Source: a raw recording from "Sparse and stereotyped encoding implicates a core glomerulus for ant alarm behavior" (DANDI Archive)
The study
The authors image odour-evoked calcium signals in the antennal lobe, the brain's first smell centre, of living clonal raider ants (Ooceraea biroi), giving alarm pheromones, general odorants or paraffin oil (negative control), to ask how alarm pheromones are represented across glomeruli and how alike this is between individuals.

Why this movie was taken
It is one of many recordings, from the unilateral alarm pheromone set; nobody chose it for what it shows. A worker 97-104 days into adulthood (ObirOrco-QF2, 15xQUAS-GCaMP6s, ie1-DsRed) received 48% 4-methyl-3-heptanol, an alarm pheromone, from 2.3 to 7.3 s. GCaMP6s in olfactory sensory neuron axons brightens as calcium rises. Right antennal lobe; up is lateral, right anterior (the picture may be rotated or mirrored). Left: fluorescence, dim planes brightened. Right: largest dF/F among planes against the first two volumes, black 0% or less, white +150%; falls are not shown, and movement or depth drift can cause speckle, patches or bright edges. Maximum projection of 8 of 33 planes (35-140 µm deep, 15 µm apart), so depth is lost. Sideways shifts were corrected per plane; bleaching was not. 40 volumes, about 1.2 s apart, 0-47.18 s; 0.385 µm per pixel.

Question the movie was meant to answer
Does fluorescence in the antennal lobe change around the odour stimulus, and if so where, when and for how long?

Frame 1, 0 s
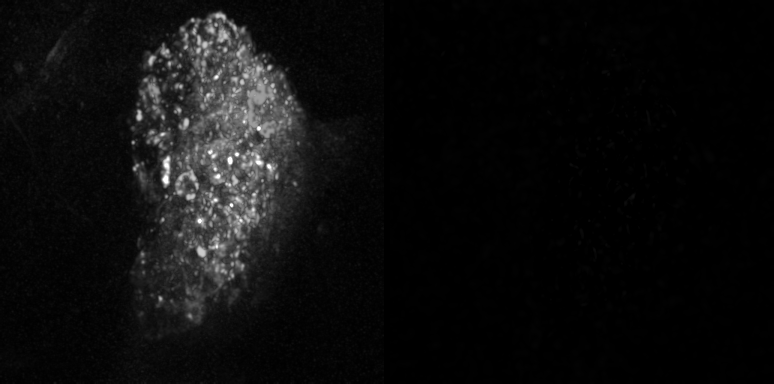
The antennal lobe is the ant brain's first smell centre, and at this moment its sensory axons are at pre-odour rest. Olfactory sensory neurons in the antenna detect odorants with receptor channels that pair a tuned odorant receptor with the co-receptor Orco. In insects generally, axons of neurons sharing a receptor converge on one glomerulus, where they synapse onto projection neurons and local interneurons; a clonal raider ant has roughly 500 glomeruli. Because Orco drives GCaMP6s here, the signal reports calcium in the incoming axons, mostly entry during spiking, rather than the lobe's output.

Resting indicator already outlines the lobe as an elongated, densely innervated mass against nearly dark surrounding brain. The fine bright grains are probably axon bundles and swellings rich in GCaMP6s, perhaps with some autofluorescent deposits, and a small ring may be axons lining a glomerulus's rim. Brightness alone therefore does not mean activity, and stacked depths blur glomerular borders.

The dF/F map is almost empty, as it must be for a volume included in its own baseline; the faint specks fit noise or slight movement. 4-methyl-3-heptanol arrives at 2.3 s, testing whether this alarm pheromone recruits few glomeruli or many, and how long their calcium stays raised.

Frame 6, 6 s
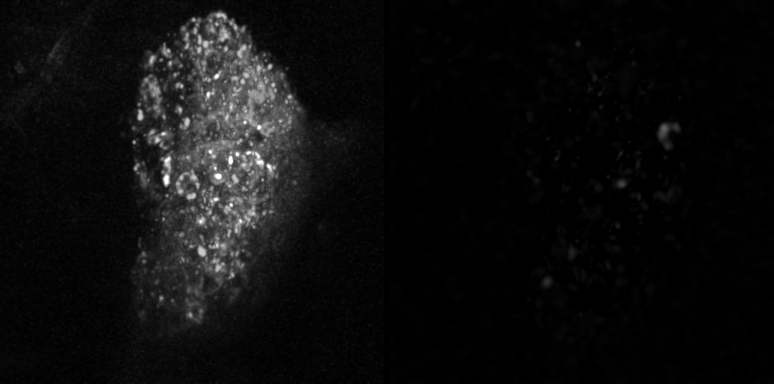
Within about a second and a half of the odour valve opening, a small set of sensory axons takes up calcium while most of the lobe stays near baseline. At 2 s the dF/F map held only thin specks; by 4 s two small patches had appeared at the lobe's anterior margin, and by 6 s they have grown into one curved focus about 9 µm across, roughly glomerular in scale, at about +50%. A weaker patch in the medial part has also persisted and strengthened since 4 s; a central spot is newer and less certain.

4-methyl-3-heptanol may be opening Orco channels containing a few receptor types, so that spikes reach the axon terminals and open their calcium channels. Timing alone does not prove this. In a repeat trial of the same odour in this ant, the same curved site is silent during the stimulus and lights up only at about 29 s, so its axons can become active without fresh odour. Spontaneous firing that happens to coincide with the stimulus is therefore a serious alternative. The curved shape could be one glomerulus or close neighbours.

The anterior focus lies where the stacked resting fluorescence is already fairly bright, so it barely shows in the raw signal. The arcs and grains that sharpened centrally began by 2 s, about when the odour valve opened, suggesting slight depth drift.

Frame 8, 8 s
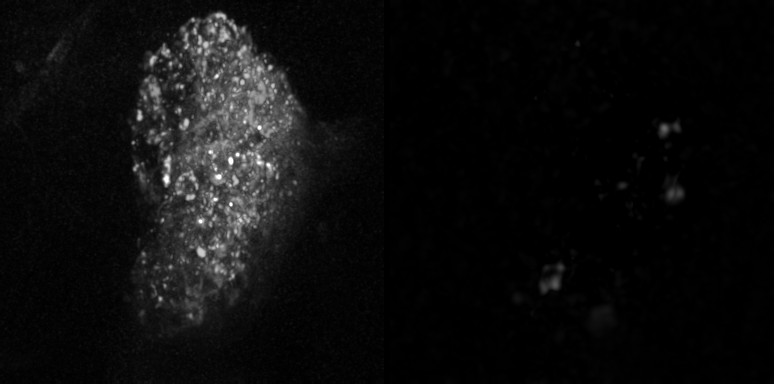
A second group of sensory axons takes up calcium as the recorded odour pulse, which ended at 7.3 s, closes. This anterior focus, medial to the first and only hinted at before, emerges by 7 s and strengthens by 8 s, while the first persists near its earlier strength. It is the better candidate for a true pheromone response: a repeat trial of the same odour in this ant brightens the same site at the same time, while it stays low in an isopropanol trial. Two other ants given this dose also respond first at about 7-8.5 s, so the vapour probably reaches the antenna some seconds after the valve opens, and may leave late as well.

The medial patch enlarges abruptly by 8 s. I trust it less: the raw texture rearranges in the same step, so the tissue probably shifted in depth. That shift may also explain why the first focus loses its lower arm and looks two-lobed. A faint, broad round patch nearer the medial edge, about 10 µm across, also rises from 7 s. It too returns with the same timing in the repeat trial, so weak axonal input to one glomerulus is likely. Most of the lobe still shows no increase, supporting a sparse response.

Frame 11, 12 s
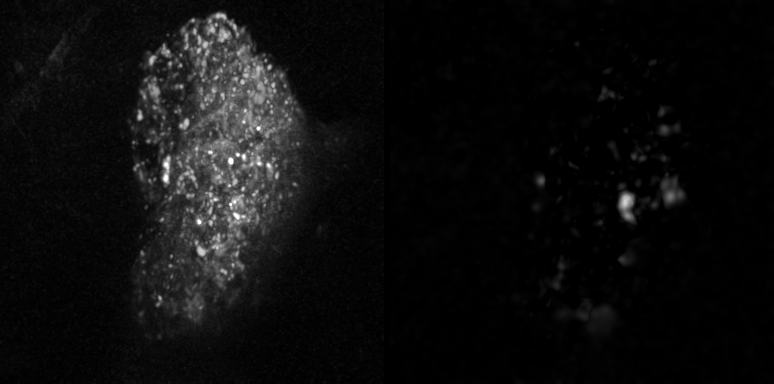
A delayed group of sensory axons now gives the strongest signal: a compact central focus, absent at 8 s, appears by 10 s and brightens through 12 s. Its onset coincides with some tissue movement: bright grains come into view there while the small ring nearby fades, which may exaggerate its 12 s peak. But the same focus appears at 8-10 s in a repeat of this odour in this ant and not with isopropanol, so delayed pheromone-driven calcium entry is the likelier cause. Its axons may carry a receptor type less sensitive to 4-methyl-3-heptanol, or may need longer to accumulate spikes.

The odour pulse ended almost five seconds ago, yet the two anterior foci have not returned to baseline: the first has dimmed to a little over half its peak, while the second stays strong and slightly broader. GCaMP6s decay alone would probably have cleared more, so those axons may still be spiking, perhaps because pheromone lingers on the antenna or the receptors switch off slowly.

Scattered specks and arcs spread across the lobe at 12 s with the movement and should not be read as recruitment of more glomeruli. The medial patch weakens after 10 s, which could be calcium clearance or tissue leaving the plane. The broader patch near the medial edge persists.

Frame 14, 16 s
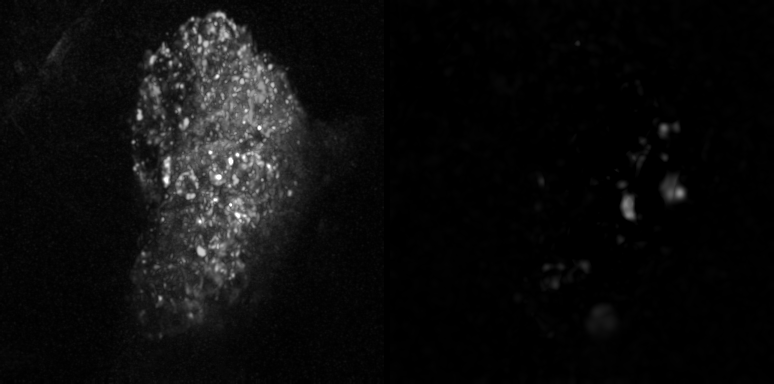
The anterior groups of sensory axons hold raised calcium almost nine seconds after the odour pulse ended, and the first even recovers: it had sunk to about half its peak by 12-13 s and regains most of it by 16 s. The tissue partly returned to its earlier depth over the same volumes, with scattered specks clearing by 15 s and the small central ring sharpening again, so some of that dip and recovery may be movement rather than firing.

In the second focus a compact bright spot at the anterior edge keeps strengthening while the broad part stays level. A repeat of this odour in the same ant brightens the same spot with a similar slow course, so it probably marks axons or a swelling with prolonged calcium entry rather than tissue that has slid into view. Continued spiking, perhaps driven by lingering pheromone, fits this better than GCaMP6s decay alone.

The central focus narrows and dims gradually, yet survives the ring's return, which supports delayed calcium entry there. A faint patch beside the medial edge, seen only at 12 s, vanishes by 13 s as the tissue settles, too abruptly for clearance. The rounded patch near the medial edge stays weakly raised, and the more posterior medial patch persists as a few weak spots that remain ambiguous.

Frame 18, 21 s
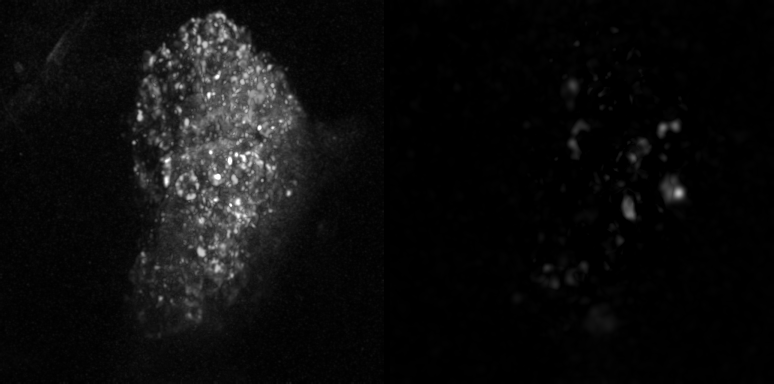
The two anterior groups of sensory axons still hold raised signal more than 13 s after the odour pulse ended: the first stays on a plateau, the compact bright spot in the second is still climbing, and the central focus fades only slightly. GCaMP6s decay alone should have lowered them clearly by now. Continued spiking driven by lingering pheromone could sustain the second and central foci, both of which show similarly long signals in a repeat of this odour in the same ant. That recurrence makes a chance shift of tissue an unlikely main cause for them. For the first focus the link to odour is weaker, so prolonged spontaneous firing is equally possible.

New signal arises in the lateral half, posterior to the first focus: a small round patch at 19 s, stronger at 21 s, joined then by a curved one. Late or spontaneous firing in other axons is possible. Movement is an alternative, because resting grains rearrange and fine specks spread across the lobe in the same step. A ring-like outline between these patches and the anterior foci may be a glomerular rim entering the plane. The patch near the medial edge stays weakly raised.

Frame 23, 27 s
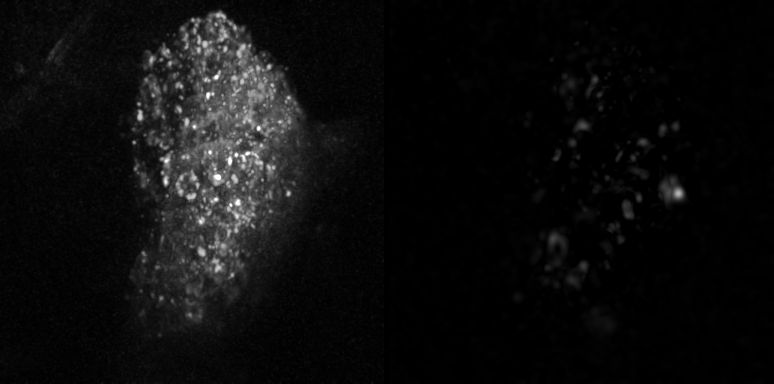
The two anterior groups of sensory axons now diverge: the first loses about half its raised signal between 21 and 27 s, while the second, with its compact bright spot, barely declines. The central focus also dims steadily. Slow, smooth fading with unchanged outlines suits axons gradually quieting as calcium is cleared, though bleaching against the fixed early baseline could add to it. The second focus's stubbornness is not peculiar to this recording, since the same spot stays bright as long in a repeat of this odour in the same ant; prolonged firing or slow calcium clearance in its axons is more likely than displaced tissue.

A separate event begins at the posterior margin of the lobe's medial half: still near baseline at 24 s, a closed ring by 25 s that persists at 27 s. It is about 6 µm across or more, the scale of a small glomerulus, so it could be spontaneous calcium entry into axons lining one glomerulus, about 18 s after the odour. It does not recur in the repeat trial, so I do not count it as an odour response. A rim sliding into the plane would look similar, although the surrounding texture shows no unusual jump when it appears. Laterally, both patches fade, the round one further, and the curved one changes form; brief spontaneous firing or slow drift could do this.

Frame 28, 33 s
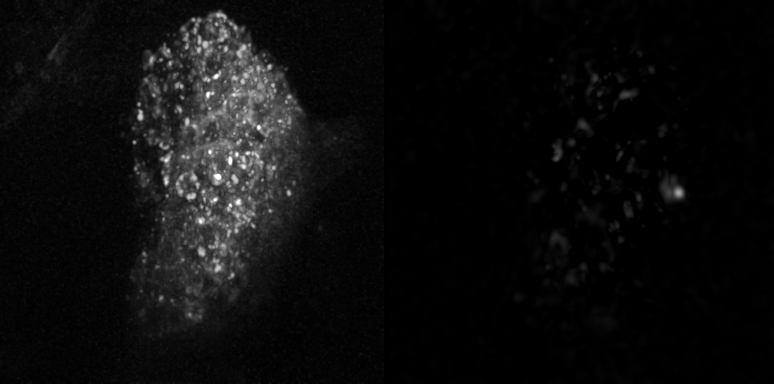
The first anterior group of axons is close to its resting level: its two lobes fade until only faint traces remain at 33 s, about 25 s after the odour ended. The central focus also keeps dimming. This slow loss fits firing tapering off and calcium being pumped out, with bleaching perhaps exaggerating it. The second focus changes least: its broad part and its compact bright spot both decline only slightly. Because that spot rises and lingers alike in a repeat of this odour, its persistence is reasonable evidence for long-lasting calcium in those axons, whether from continued firing or slow clearance.

The posterior ring fades gradually to a faint, incomplete outline, and the patch near the medial edge nearly disappears. For the ring, an abrupt start followed by smooth decay is how a brief calcium rise in one glomerulus's axons would behave, though a rim leaving the plane is not excluded. The medial-edge patch has the time course of a weak, slow odour response.

Meanwhile, a curved streak appears in the lateral lobe from about 29 s, and a posterior-margin spot strengthens by 31 s. With no new odour and specks still scattered nearby, drift is likelier than late recruitment.

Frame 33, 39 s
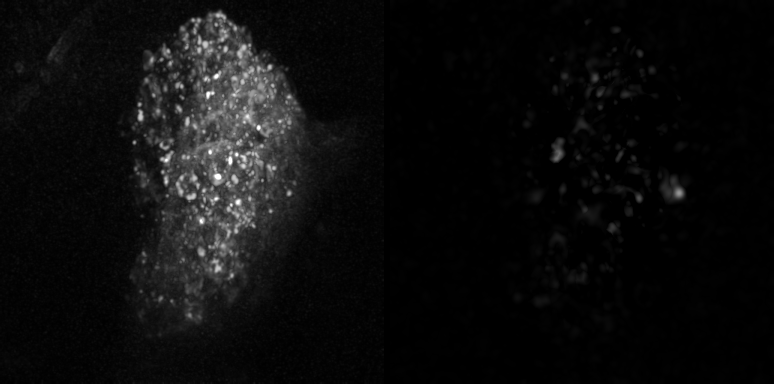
The first anterior group of axons returns near baseline, and no new odour-linked activity appears. Its focus is down to faint fragments that change shape between volumes and are almost gone by 39 s, about 32 s after the odour ended. The central focus has sunk to a weak remnant. In the second focus, the broad part stays weakly raised and the compact spot dims only slightly. A steady outline this long after offset could suggest displaced tissue, but the same axons hold a similar signal at this time in a repeat of the odour, so slow decline of a real response is more likely. Bleaching over the recording makes the remaining rise, if anything, an underestimate.

The posterior ring continues to fade. The posterior-margin spot instead keeps brightening through 39 s. Spontaneous calcium entry could do this, but the spot lies beside bright resting grains and flickers irregularly in other trials of this ant, so a slight shift is likelier. Thin streaks and specks across the lateral and central lobe strengthen together up to 38 s and weaken together by 39 s. Such shared, scattered change suggests small tissue movements rather than separate glomeruli becoming active.

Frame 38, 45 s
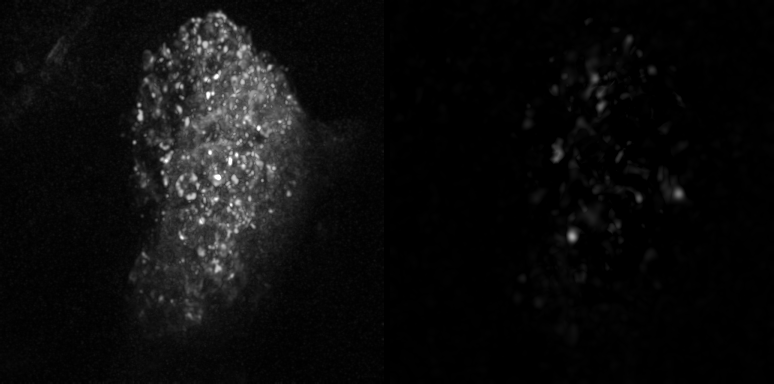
The lobe shows no renewed pheromone response almost 38 s after the odour ended, but one new compact signal appears in its medial half, toward the posterior side. It is faint at 41 s, clear by 42 s and the strongest point in the dF/F map by 45 s. The spot looks smaller than the anterior glomerulus-sized foci, and a bright grain emerges at the matching place in the resting signal. Spontaneous calcium entry into one axon swelling could brighten that grain, but a swelling drifting into the plane would too. Because specks spread again across the lobe and a lateral cluster strengthens from 42 s, I favour drift.

In the second anterior focus, the compact spot declines slowly to just over half its peak while the broad part breaks into faint streaks at under half. Calcium in these axons is therefore still only partly cleared, a tail of similar length to the one this odour evokes in a repeat trial. The posterior-margin spot dips at 40 s and recovers as the specks do, which again suits a displaced structure better than continued firing.

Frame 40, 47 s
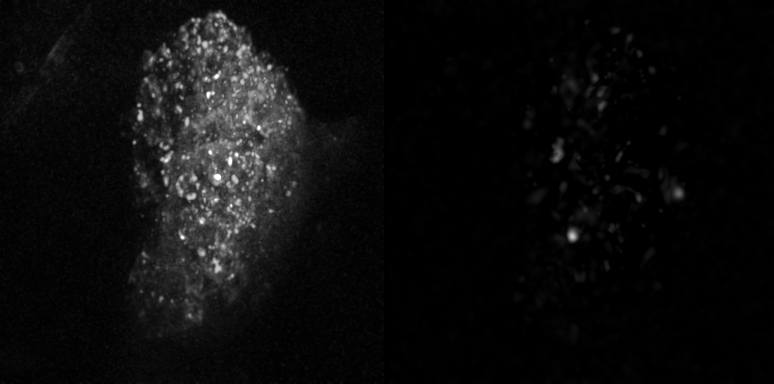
The lobe ends the recording without a renewed pheromone response, 40 s after the odour stopped. In the second anterior focus, the compact spot dims to about half its peak with its outline intact, and the broad part survives only as faint streaks; the central focus is no longer distinct from its surroundings. Calcium in these axons has probably fallen most of the way back, with a residual tail in the second focus.

The medial-half spot is strongest and still brightening, and the posterior-margin spot holds its shape. Neither follows the odour in a repeat trial, so spontaneous calcium entry or swellings drifting to a new depth are the likelier causes. The lateral cluster weakens while a faint diffuse patch appears beside it at 47 s, too briefly to call activity.

Overall, the most credible odour response is sparse: the second anterior focus, the delayed central focus and a faint patch near the medial edge, all rising at about 7-10 s, fading over tens of seconds, and recurring at the same places when the same ant smells 4-methyl-3-heptanol again. The first anterior focus starts earlier and does not recur during the stimulus, so its link to the odour is doubtful. Without a paraffin oil trial, a response to the puff itself cannot be excluded.

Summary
Odorant receptors paired with Orco drive spikes in antennal sensory neurons, whose axons carry calcium signals into antennal-lobe glomeruli; GCaMP6s reports this input, not the lobe's output. At 0 s the axons are at pre-odour rest. During 4-methyl-3-heptanol (2.3-7.3 s), one anterior group of axons brightens by 4 s to about +50% by 6 s. A second anterior group, medial to it, emerges around 7 s, with a faint round patch near the medial edge. A compact central focus appears by 10 s. Most of the lobe shows no coherent rise, in line with the sparse alarm-pheromone responses reported in this species [PMC11265976].

The first group dips at 10-13 s, recovers, then fades from 21 s and is nearly gone by 39 s. The second falls slowly: its compact spot is at about half its peak at 47 s, its broad part lower. The central focus fades to near baseline by about 40 s, as does the medial-edge patch. The tissue also moves: a small resting ring fades at 12 s and is back by about 15 s. Several later spots, including the medial-half one prominent at 47 s, are displaced structures or spontaneous activity.

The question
Largely answered for where and when. In a repeat of the same odour in this ant, the second anterior focus (from about 7 s), the central focus (from 8-10 s) and the faint medial-edge patch (from 7 s) return at the same places with closely matching time courses, and they stay low with isopropanol. They are the credible response. The first anterior focus is not: in the repeat it is silent during the odour and lights up at about 29 s, so spontaneous firing may explain it. The response lasts tens of seconds: the medial-edge patch and central focus are near baseline by about 40 s, and the second focus is still raised at 47 s. Exact duration is blurred by drift, bleaching and an early fixed baseline. Stacked depths prevent glomerulus identification, and without paraffin oil a response to the puff is not excluded.

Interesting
1. The second and central foci stay raised long after the odour ends, in both trials, and two other ants given this dose also keep signal for tens of seconds. I am fairly sure the tail is neural, not drift, but unsure why. Lingering pheromone, slow receptor shut-off or slow calcium clearance could explain it. Measuring odour clearance at the antenna and recording single sensilla would separate these.

2. The credible response begins about 5 s after the valve opens, and the central focus later still. Other ants given this dose also start at about 7-8.5 s, so slow vapour delivery is likely; the central focus may add a less sensitive receptor type. Confidence is moderate. A photoionisation trace at the antenna and trials across doses would show whether its extra delay shortens with concentration.

3. The first anterior focus can switch on early in the odour or long after it, with the same curved shape. Its axons may fire spontaneously in long bouts, or respond unreliably. Confidence is moderate that it is not locked to the odour. Long recordings without odour, with a calcium-independent axonal label, would test it.

